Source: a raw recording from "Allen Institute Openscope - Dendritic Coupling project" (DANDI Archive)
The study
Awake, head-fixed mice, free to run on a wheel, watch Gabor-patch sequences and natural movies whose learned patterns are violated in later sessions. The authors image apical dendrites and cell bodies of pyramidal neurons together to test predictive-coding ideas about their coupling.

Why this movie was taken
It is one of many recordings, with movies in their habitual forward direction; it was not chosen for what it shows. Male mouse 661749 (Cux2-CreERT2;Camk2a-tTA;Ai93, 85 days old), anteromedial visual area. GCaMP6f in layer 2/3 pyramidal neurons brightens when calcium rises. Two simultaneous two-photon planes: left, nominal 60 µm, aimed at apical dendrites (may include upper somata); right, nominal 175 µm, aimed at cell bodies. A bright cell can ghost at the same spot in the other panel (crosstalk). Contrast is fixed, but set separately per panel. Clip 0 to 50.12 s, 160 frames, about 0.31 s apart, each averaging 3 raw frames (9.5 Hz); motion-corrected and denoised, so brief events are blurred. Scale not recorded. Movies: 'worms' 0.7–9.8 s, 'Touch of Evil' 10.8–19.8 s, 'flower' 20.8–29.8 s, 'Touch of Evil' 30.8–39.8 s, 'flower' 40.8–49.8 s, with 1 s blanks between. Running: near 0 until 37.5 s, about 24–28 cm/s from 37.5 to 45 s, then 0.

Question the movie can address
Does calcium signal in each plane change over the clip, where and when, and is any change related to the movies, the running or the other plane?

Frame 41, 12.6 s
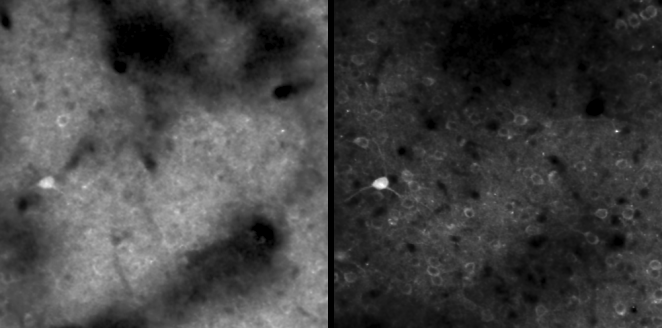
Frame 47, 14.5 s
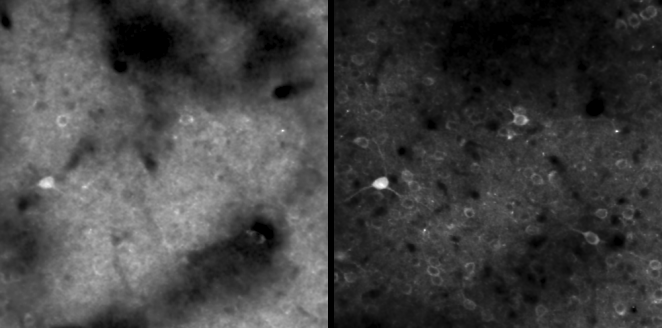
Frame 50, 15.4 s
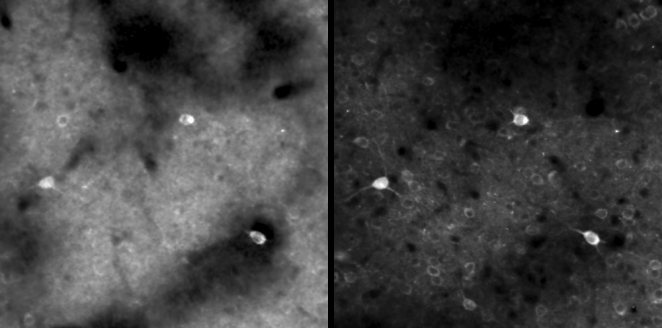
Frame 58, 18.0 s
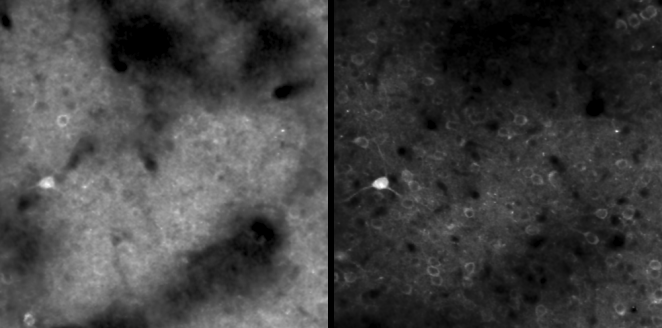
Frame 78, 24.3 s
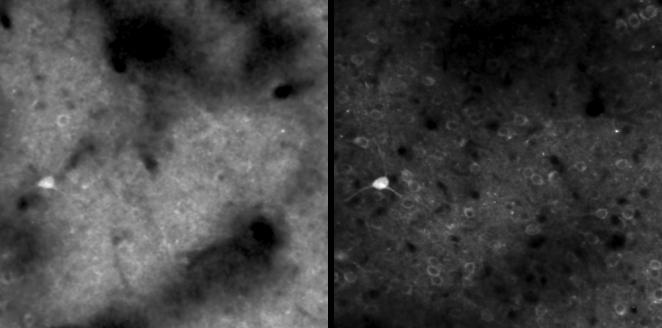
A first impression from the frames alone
The far-side group's three clear bursts all fall about 8 s into different movies. The notes stress that this group co-fires in three movies but do not follow up its shared delay. The bursts at 8.8, 28.7-29.0 and 38.8-39.1 s come about 8.1, 7.9-8.2 and 8.0-8.3 s after onset of 'worms', 'flower' and 'Touch of Evil'. Its lower-edge member also fires alone at 18.6 s, 7.8 s into the first 'Touch of Evil'. A recurring ensemble locked to elapsed time, or to a slow internal cycle aligned with trials, is therefore a better description than random recurrence (inference). Counterevidence: a weak flash at 41.0 s just after onset, a weak flicker at 35.3 s, no clear repeat near 49 s, and the summary's report that in later recordings it fired about 0.5 s after 'Touch of Evil' onset.

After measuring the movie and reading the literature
Lasting cell group, but no eight-second clock
Five spots, at least four of them cell bodies, in a mouse's visual cortex flashed together about eight seconds into three of five film showings but also at four other times, and in none of ten later showings, so this is not a clock, although five and then four of the same spots still flashed together 8 and 31 days later.

The trigger of these bursts is untested: no pupil, eye or body-movement record was available, and only 15 film presentations of this mouse could be examined.

The bursts are seen. Four cell bodies at the right of the deep plane, and a fifth spot in mid-field that the first reader missed, brighten together at 8.8, 29.0 and 39.1 s, 8.1-8.3 s into three different films. Image shift is at most 0.05 px and the upper-plane signal is 3-19% of the deep one. The first two bursts are nearly private to the group (1 and 2 of 68 other active spots rise); the third, during running, includes 15 of 68.

The proposed clock is not supported. Only 3 of 7 group events fall near 8 s; the others come 4.5, 0.2, 3.0 and 4.9 s into films, and the fifth film has none. The chosen three look regular (p 0.0017), all seven do not (p 0.81), and some three of 7-8 random events agree to 0.3 s in about one simulation in ten. Across all five films there is no field-wide elapsed-time repeat (p about 0.3).

Evidence on the other side: the first four films alone are aligned (p about 0.015, mainly through this group), one separate dendrite-like spot also peaks about every 10 s, and bursts near 8 s occur in 3 of 5 presentations on day 85 against 0 of 10 later (p 0.022). A slow cycle limited to this session remains possible. These subsets and windows were chosen after seeing the data.

The co-firing itself lasts. At the registered places, 5 of 5 members share two strong events on day 93, and 4 of 5 share one on day 116. With all listed events removed, members still correlate more than other spots do (median r 0.61, 0.58, 0.47; p 0.0056, 0.0009, 0.0012). Identity across days is inferred from position and co-firing, since the planes differ by about 10 µm.

On the later days the group fires at 'Touch of Evil' onset in 3 of 3 presentations, against 0 of 2 on day 85 (p 0.10). That is a lead, not a learning effect.

Could processing have made it? The authors' denoising and the 3-frame averaging blur time by about 0.3 s, so they can make members look simultaneous and latencies look equal within a frame. They cannot create bursts 10 s apart or join cells 100 px apart. The 50 s excerpt is the real weakness: five presentations allow an apparent rhythm by chance.

Ensembles lasting weeks in layer 2/3 visual cortex are known (PMC8376248). This adds one example, in area AM during films.

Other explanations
1. Fixed elapsed-time or end-of-movie anticipation signal, about 8%. For: 3 (weakly 4) of the first four movies. Against: absent in movie 5 and in 10 of 10 later presentations; 4 of 7 events off phase.

2. Slow cycle of about 10 s in this session, aligned with trials and broken by running, about 20%. For: intervals near 10 s in the group and in the spot at (380,278); 3 of 5 against 0 of 10 presentations. Against: four cycles at most, a post-hoc subset, no effect in the mean of the rest of the field, and an off-phase event at 35.3 s, before clear running. It cannot be told apart from a delay with fixed 10 s trials.

3. Arousal, eye movement, blink or body movement as the proximate trigger, about 40%; not exclusive of the favoured account. Untested. For: 4 of 7 events lie between 37.5 and 46 s, around the running bout; at 39.1 s, 15 of 68 other spots also rise and the right-panel median is up 2.8 z. Against: at 8.8 and 29.0 s the wheel speed is near 0, only 1-2 of 68 other spots rise, and there is no image shift.

4. Movie content. One shared feature at 8 s in three films is unlikely, since 'flower' at 49 s and all later presentations fail. 'Touch of Evil' onset is followed by a group event in 3 of 3 later presentations and 0 of 2 on day 85 (Fisher p 0.10).

5. Motion, display or crosstalk artefact: excluded as the source by checks.

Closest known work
- PMC8376248 (passages read), the nearest. Same: layer 2/3 pyramidal ensembles in awake mouse visual cortex, about half or more stable, keeping ~68% of their neurons up to 46 days. Differs: spontaneous and grating sessions, not natural movies in AM. Left as new here: one example in AM during natural movies, and its firing time differing between days (untested as an effect).
- PMC8397750 (passages read). Same: sparse episodes in repeated natural movies over weeks. Differs: in V1 the episodes kept their time and varied in gain; here the firing time moved.
- PMC13496207 (passages read). Same: passive timing signals in medial visual and parietal cortex, attributed to intrinsic relaxation. Differs: 0.5-2.5 s intervals and ramping, not sharp bursts at 8 s.
- PMC10849505 (passages read). V1 activity at an expected, omitted time. Differs: sub-second sequences.
- PMC9481246 (passages read). Behavioural state changes movie responses and can look like drift. Differs: population similarity in Neuropixels data.
- PMC10781645 (abstract only). Ultraslow oscillations in entorhinal cortex, tens of seconds to minutes; another area.

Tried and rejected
- Motion and crosstalk as the source of the bursts: rejected.
- Field-wide elapsed-time code: not found over five movies in this clip, two later sessions or another mouse.
- More units with the 10 s rhythm: outside the group, 2 spots exceed r 0.6 in movies 1-4 (0.19 expected, p 0.035), but rec_15985222 also has 2 (p 0.007) without any 8 s group event.
- Co-firing resting on single events: tested in a check. Dropping the 39.1 s burst lowers median r from 0.95 to 0.80; dropping the day-116 onset event lowers it from 0.82 to 0.52; both stay above the null even with all events removed. The weakest single pairs fall to 0.06-0.25.
- The day-93 event at 41.0 s: 3 members by the rise rule, but only 2 of 5 above 0.1 dF/F, and at the start of running; weak.
- The end of rec_15985294 (50.1 s): passes the rise rule with changes of 0.01-0.05 and 0 of 5 members above 0.1; not treated as a burst.
- rec_15984742: maximum deep-panel change 5.7%, no spot passed the threshold; counts neither way.

